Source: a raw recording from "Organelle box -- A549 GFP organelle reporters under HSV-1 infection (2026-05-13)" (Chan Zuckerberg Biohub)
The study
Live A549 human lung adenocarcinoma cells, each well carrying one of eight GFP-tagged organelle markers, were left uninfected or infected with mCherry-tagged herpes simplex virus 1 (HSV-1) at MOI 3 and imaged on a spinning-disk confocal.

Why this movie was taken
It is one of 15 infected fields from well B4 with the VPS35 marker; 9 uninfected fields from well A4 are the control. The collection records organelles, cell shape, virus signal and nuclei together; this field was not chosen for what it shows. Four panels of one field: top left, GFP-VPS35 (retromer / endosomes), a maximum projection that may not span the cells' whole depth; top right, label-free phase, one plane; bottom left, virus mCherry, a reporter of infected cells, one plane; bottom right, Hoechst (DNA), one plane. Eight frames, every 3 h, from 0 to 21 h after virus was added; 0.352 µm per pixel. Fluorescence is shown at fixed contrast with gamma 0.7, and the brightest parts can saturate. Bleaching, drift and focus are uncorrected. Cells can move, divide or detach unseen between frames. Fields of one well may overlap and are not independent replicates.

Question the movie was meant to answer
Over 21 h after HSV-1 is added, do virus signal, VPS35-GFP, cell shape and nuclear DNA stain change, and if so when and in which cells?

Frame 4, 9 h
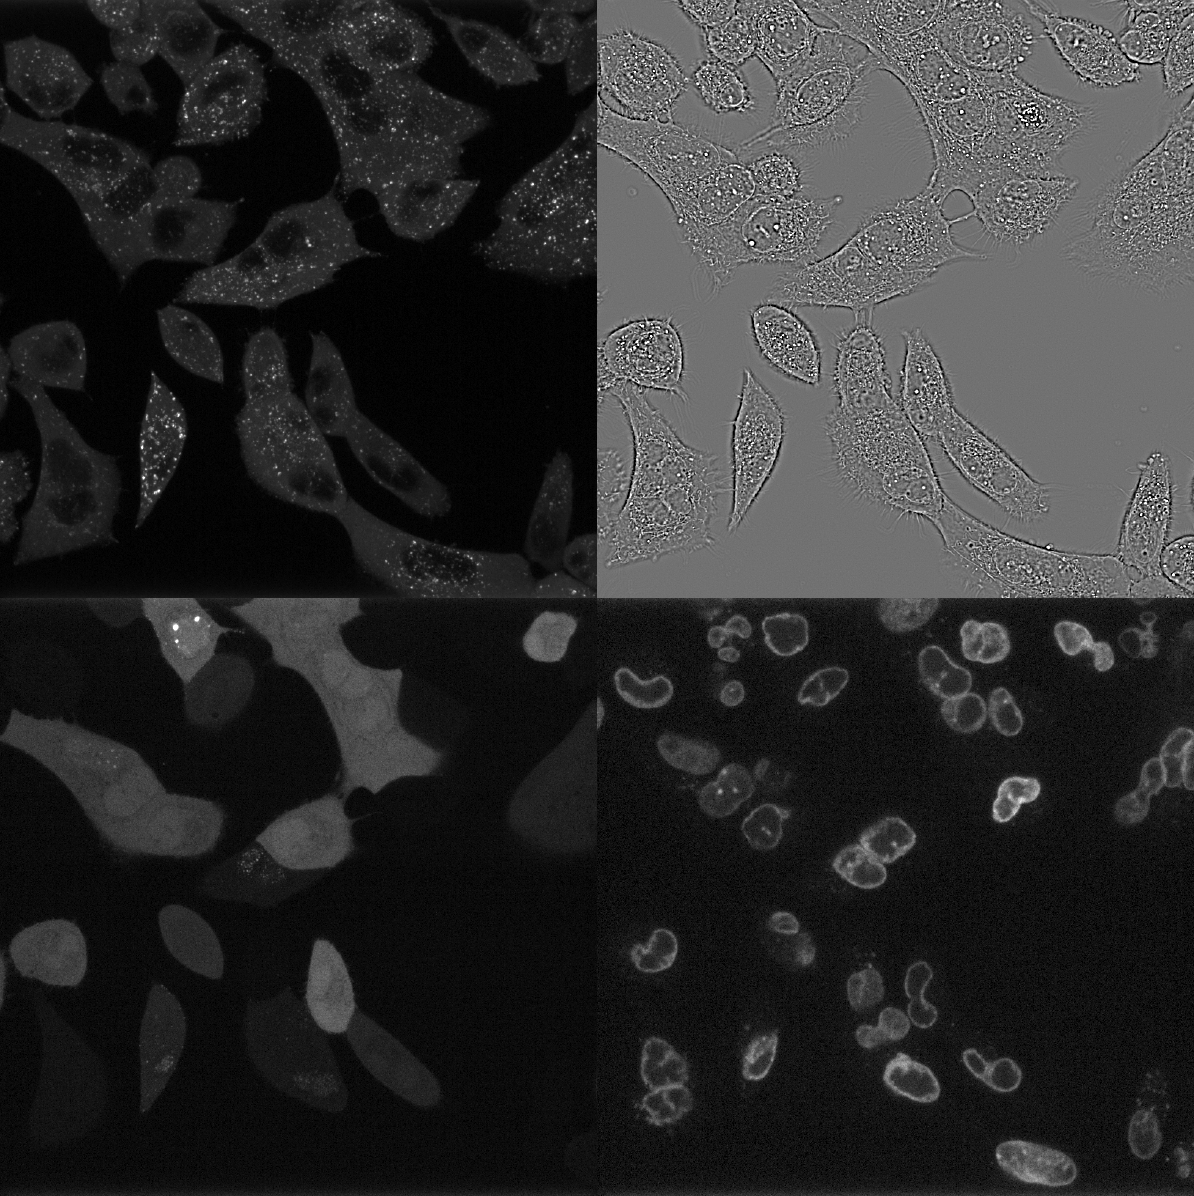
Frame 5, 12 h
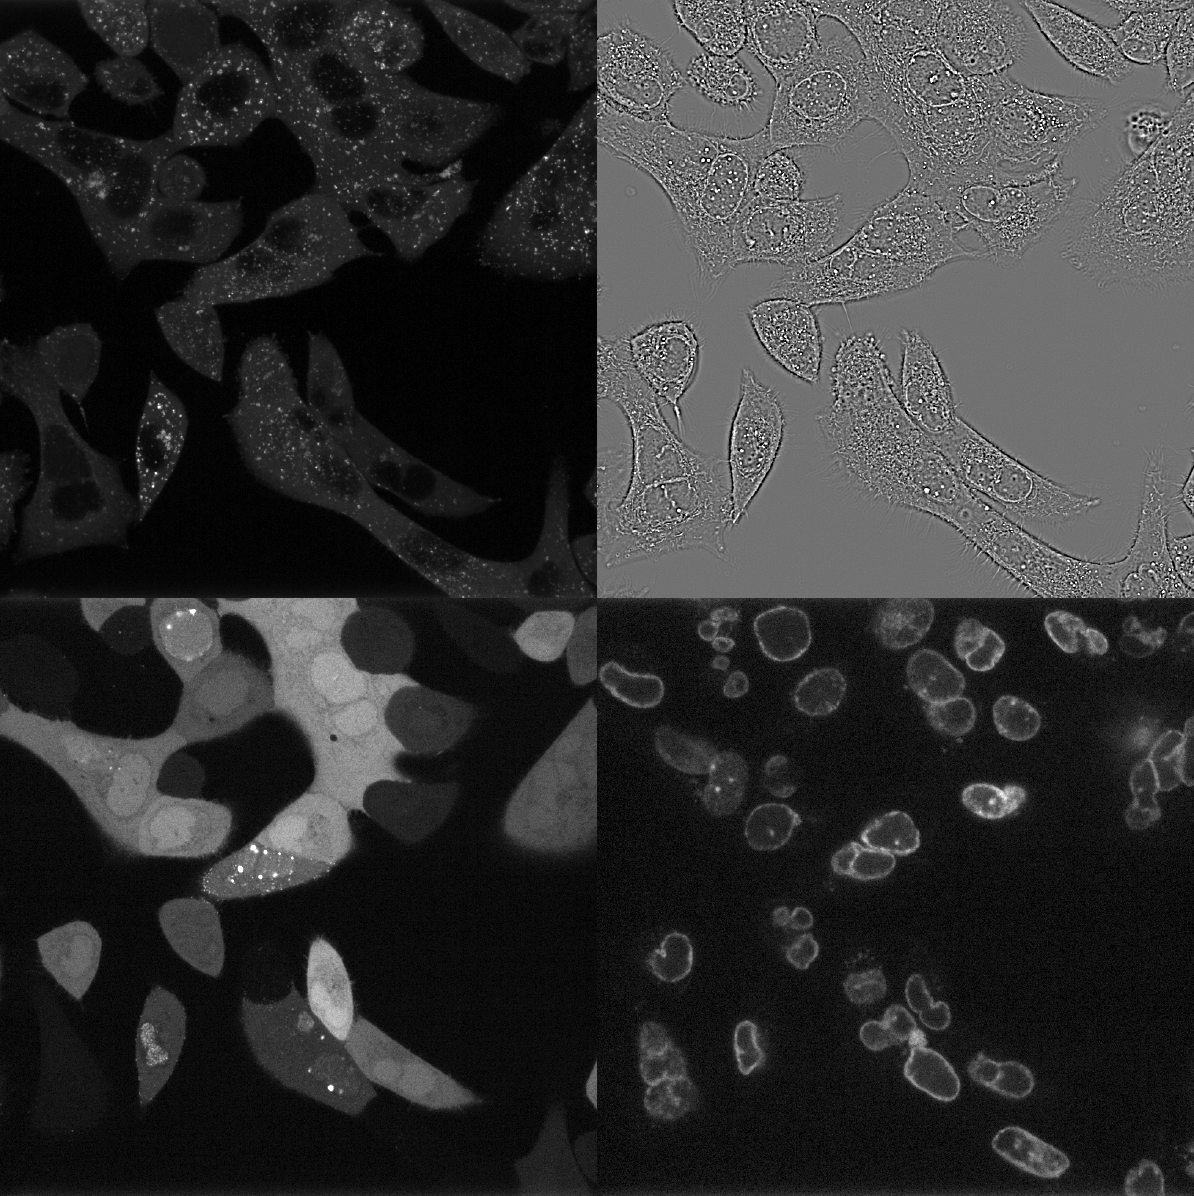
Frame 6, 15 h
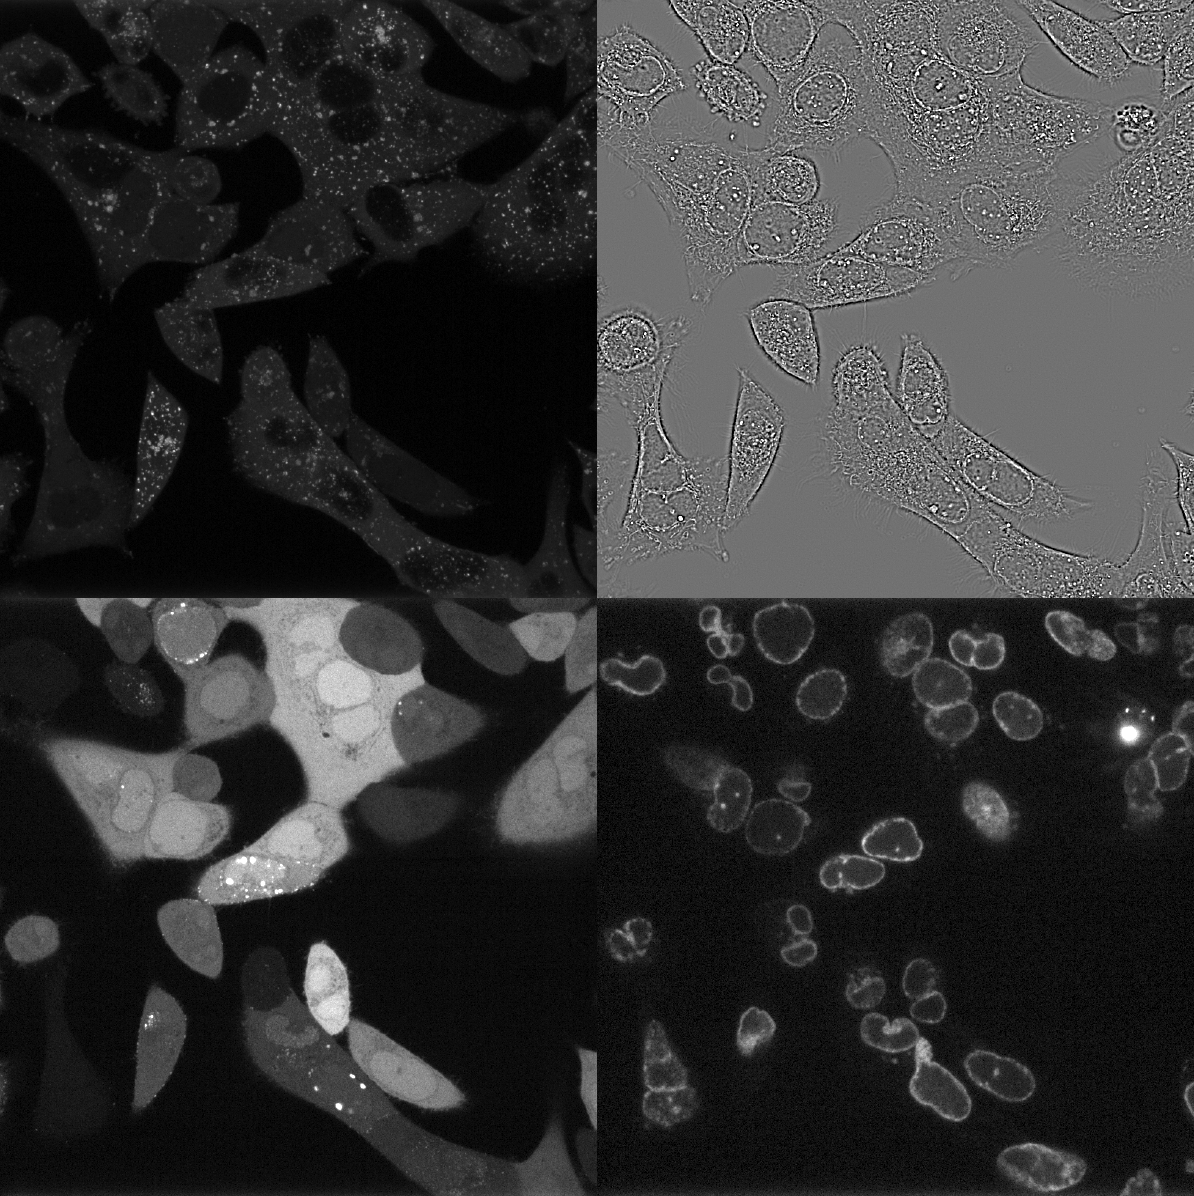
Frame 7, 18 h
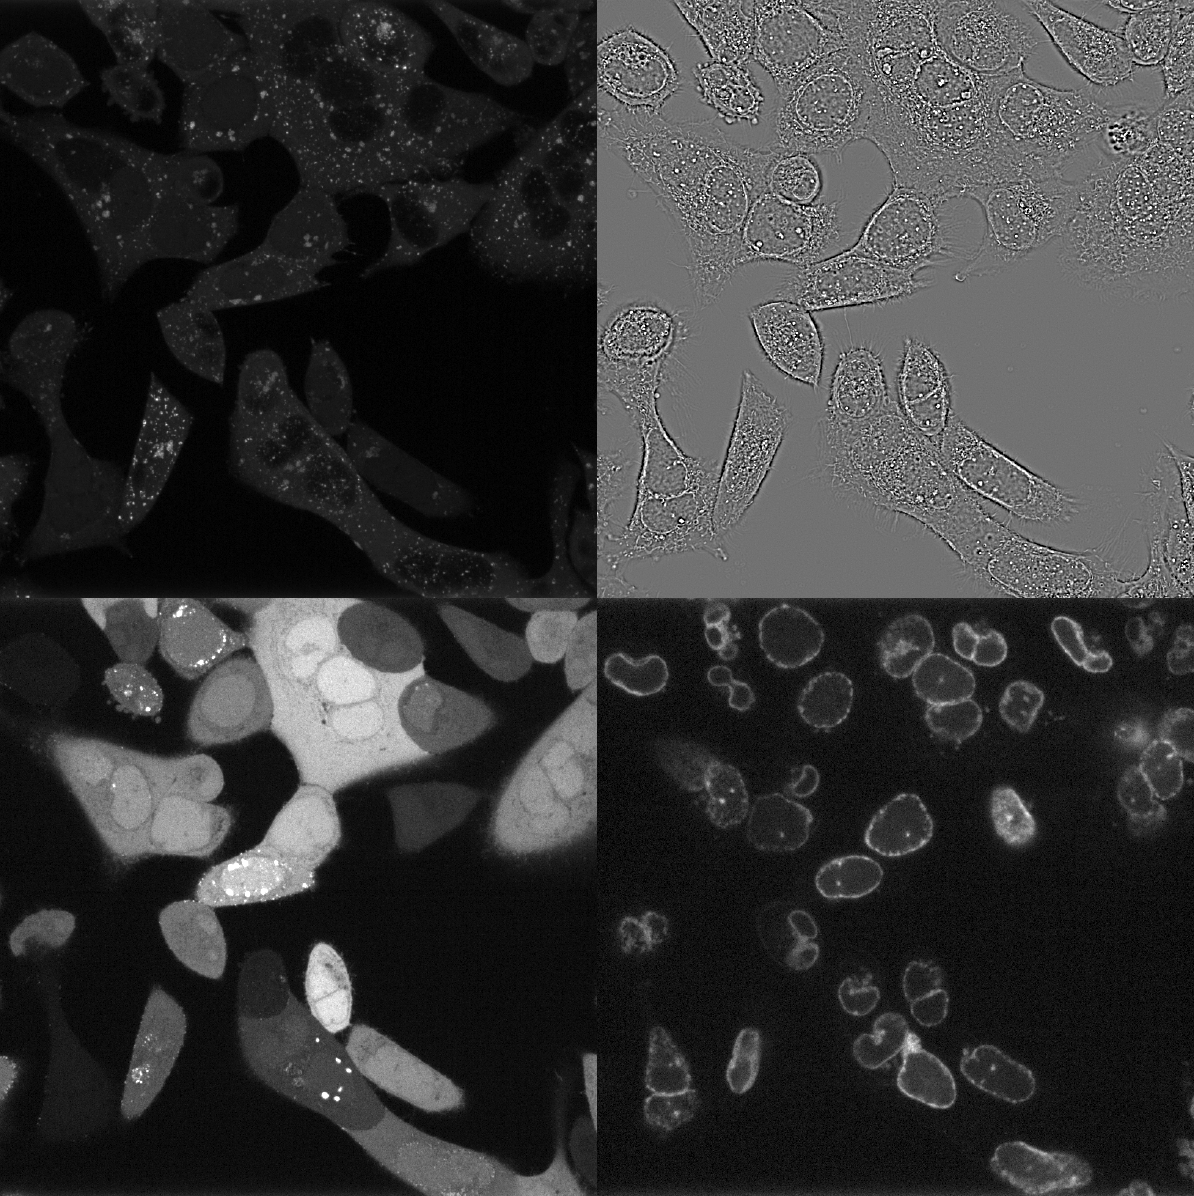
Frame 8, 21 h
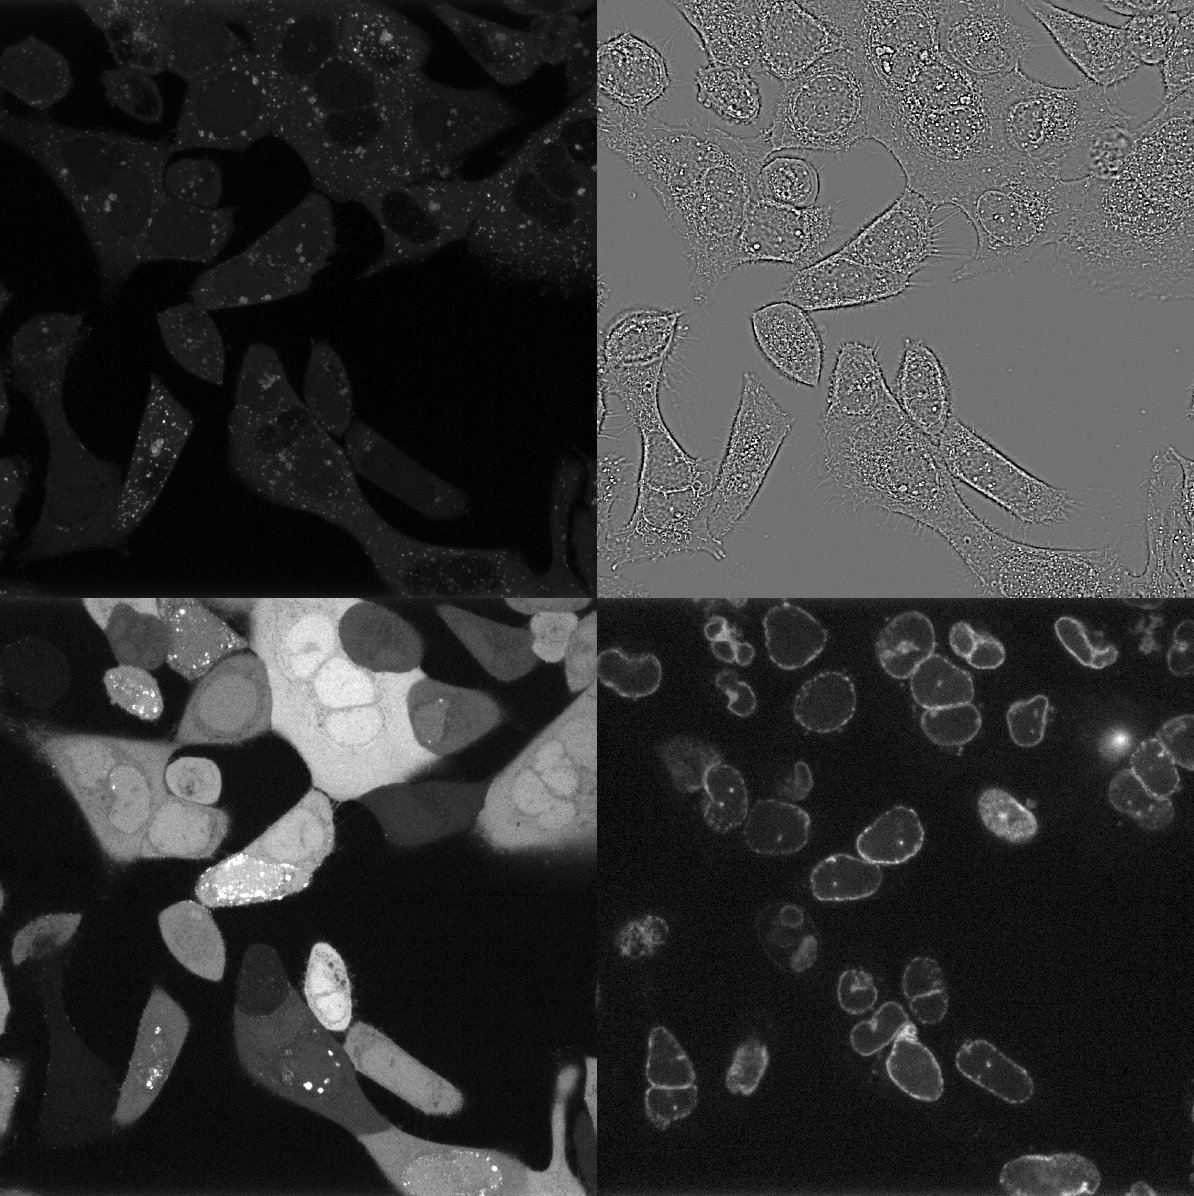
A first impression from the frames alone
Full chromatin margination with reporter stalled at a few percent of the brightest cell. Frames: these cells turn faintly positive by about 9 h, have rim-biased Hoechst and almost no VPS35 puncta by 18 h, yet stop at about 2–3% of the brightest cell's mCherry. Established: HSV-1 replication compartments displace host chromatin, and single-cell viral expression is very variable. Inference: nuclear and endosomal remodelling can run almost fully without strong reporter, through reporter-deficient genomes, a block in late expression, or host shutoff acting on cells with little viral output. Counting infected cells by mCherry alone would misclassify them.

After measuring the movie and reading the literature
Hollowed nuclei despite very faint virus reporter
At two sites in one herpes-infected field, two nuclei became strongly hollow and endosome spots were few although the virus's red reporter stayed at about 3% of the brightest cells, which probably reflects the known large cell-to-cell spread in herpes gene expression.

The tests that would settle the cause, stains for viral DNA and viral proteins and a z-stack, are not in these data. What follows is what is seen.

When herpes simplex virus replicates, its DNA factories push host chromatin against the envelope, so a Hoechst-stained nucleus looks hollow. The first reader noticed cells on the left that became hollow and lost VPS35 puncta while viral mCherry stayed dim. This holds at two sites: a cell at upper left, and a lower-left unit with two adjacent nuclei. Their mCherry appears at 6-9 h and settles at about 5-7 linear units, against a pooled 99th percentile near 200 and median 62-76. It still exceeds every uninfected nucleus (maximum 1.43, n=625). The rim-to-core index reaches 3.1-3.6 in 2 of the 3 nuclei, against a control maximum of 2.05; the third is less hollow. Puncta cover is about 1-2% late.

Several results narrow the reading. Dim nuclei are generally hollow less often than brighter ones, for example 9 of 20 against 28 of 42 at 9 h and 1 of 4 against 55 of 78 at 21 h. Reporter level and hollowing are therefore linked, and these sites are exceptions. The plateau is common. Puncta loss is common too, does not track mCherry, and the lower-left unit looked puncta-poor before any red signal. By 18 h no segmented infected nucleus falls in the control range, so a low threshold would count these cells.

The full combination appears in 0 of 3 other infected fields. Weaker examples occur in 3 of 3, two of them with an index inside the control maximum, and puncta are not consistently lost. It is absent in 2 of 2 uninfected movies. All infected fields share one well.

Single-slice Hoechst could exaggerate a rim, and the GFP projection could miss puncta. Controls imaged alike never look like this, and both compartments are dim in every frame, so I give artefact about 5%.

The record has no paper and does not name the promoter. The nearest paper opened, PMC5161387, shows that HSV-1 mCherry level tracks the number of genomes that start replicating and stays consistent within a cell. PMC12153267 shows immature capsids in cells with little late protein, and PMC6832731 links marginalisation to replication-compartment growth. What remains new is seeing a dim reporter beside live chromatin and VPS35 changes, at two sites.

I infer a low-output infection (55%) over reporter-deficient genomes (18%). It is a real but modest example of known single-cell heterogeneity.

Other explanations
1. Reporter-deficient or silenced genomes, with otherwise normal replication. About 18%. For: U index 3.3 at mCherry 2.2 at 9 h. Against: the dim tail looks continuous (5th and 10th percentile 11 and 15 at 21 h), with no evident separate class. Precedent for a silenced reporter is KSHV, not HSV-1 (abstract). Untested.

2. General shutoff or translation failure. About 14%. For: VPS35-GFP around these nuclei is somewhat low (7.2-9.2 against a median of 10.3 at 21 h), and L was puncta-poor early. Against: GFP is about 70-90% of the median while mCherry is about 10% or less. GFP also falls in controls (23.5 to 14.9).

3. Late block with replicated DNA. About 8%. For: cells below a late-protein threshold still form B capsids. Cannot be assessed: the record does not name the mCherry promoter.

4. Plane, projection, leakage or halo artefact. About 5%. Hoechst and mCherry are single slices, not stated to share a plane, so a rim could be exaggerated by where the slice cuts. GFP is a maximum projection that may not span the cell, so puncta could be missed and nuclear GFP is unreliable. Against: controls imaged alike never exceed 2.05; nucleus and cytoplasm are both dim in every frame with sharp outlines. Bleaching cannot explain it: a neighbour rises from 20.5 to 86.3. No z-stack was available to exclude this fully.

5. Dying cell. Low: no condensation or detachment seen in U or L through 21 h.

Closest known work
Nearest, PMC5161387 (opened): mCherry-expressing HSV-1. Expression varies widely between cells, correlates with number of initiating genomes, and relative level is consistent through infection. Left as new: only the pairing of a dim reporter with live chromatin and VPS35 readouts, at two sites.

PMC12153267 (opened): cells sorted by late Us11-Venus. Cells below a threshold make B capsids but few mature ones. Differs: subpopulations and EM, no live chromatin index in the passages read.

PMC6832731 (opened): chromatin marginalisation goes with replication-compartment growth in live Vero cells. For tomography, cells were sorted by EYFP, so non-expressing cells were excluded.

PMC7948757 (opened): dual reporter staging, strong single-cell heterogeneity, chromatin displacement cited as established, early endosomes remodelled by stage. Low-reporter remodelled cells not seen in the passages read.

PMC6570482 (opened): extreme variability of viral expression and abortive infection.

PMC10374626 (opened): heterogeneous HSV-1 protein levels, low-viral-load subpopulations, replication compartments scored per cell.

PMC4234296 (not opened, abstract): silenced GFP is an unreliable infection marker for KSHV.

PMC8066283 (not opened, abstract): VPS35 overexpression reduces HSV.

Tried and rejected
- First nuclear segmentation merged touching nuclei and gave a weak rim index. Replaced with a peak-band index and solidity filter; nuclei at borders or of low solidity are therefore not counted.
- Automatic tracking of U failed at 12, 15 and 21 h (matches 82-100 px away); hand-placed regions were used for intensity.
- Rejected as low-mCherry examples: B_4_13 at (143, 518), out-of-focus object with no rim; B_4_8 at (494, 486), fragmented, index 0.84.
- 'Stalled' as a special property: plateauing is common and independent of level.
- Puncta loss as a function of mCherry: no significant correlation at 21 h (rho -0.09, p 0.40).
- General independence of hollowing from reporter: contradicted by lower hollow fractions in dim nuclei.
- 'mCherry counting would miss them': no segmented infected nucleus is below 1.5 at 18 h (n=91) or 21 h (n=82). At 9 h 3 of 40 hollow nuclei and at 12 h 1 of 46 are below it. A high threshold would still miss them.

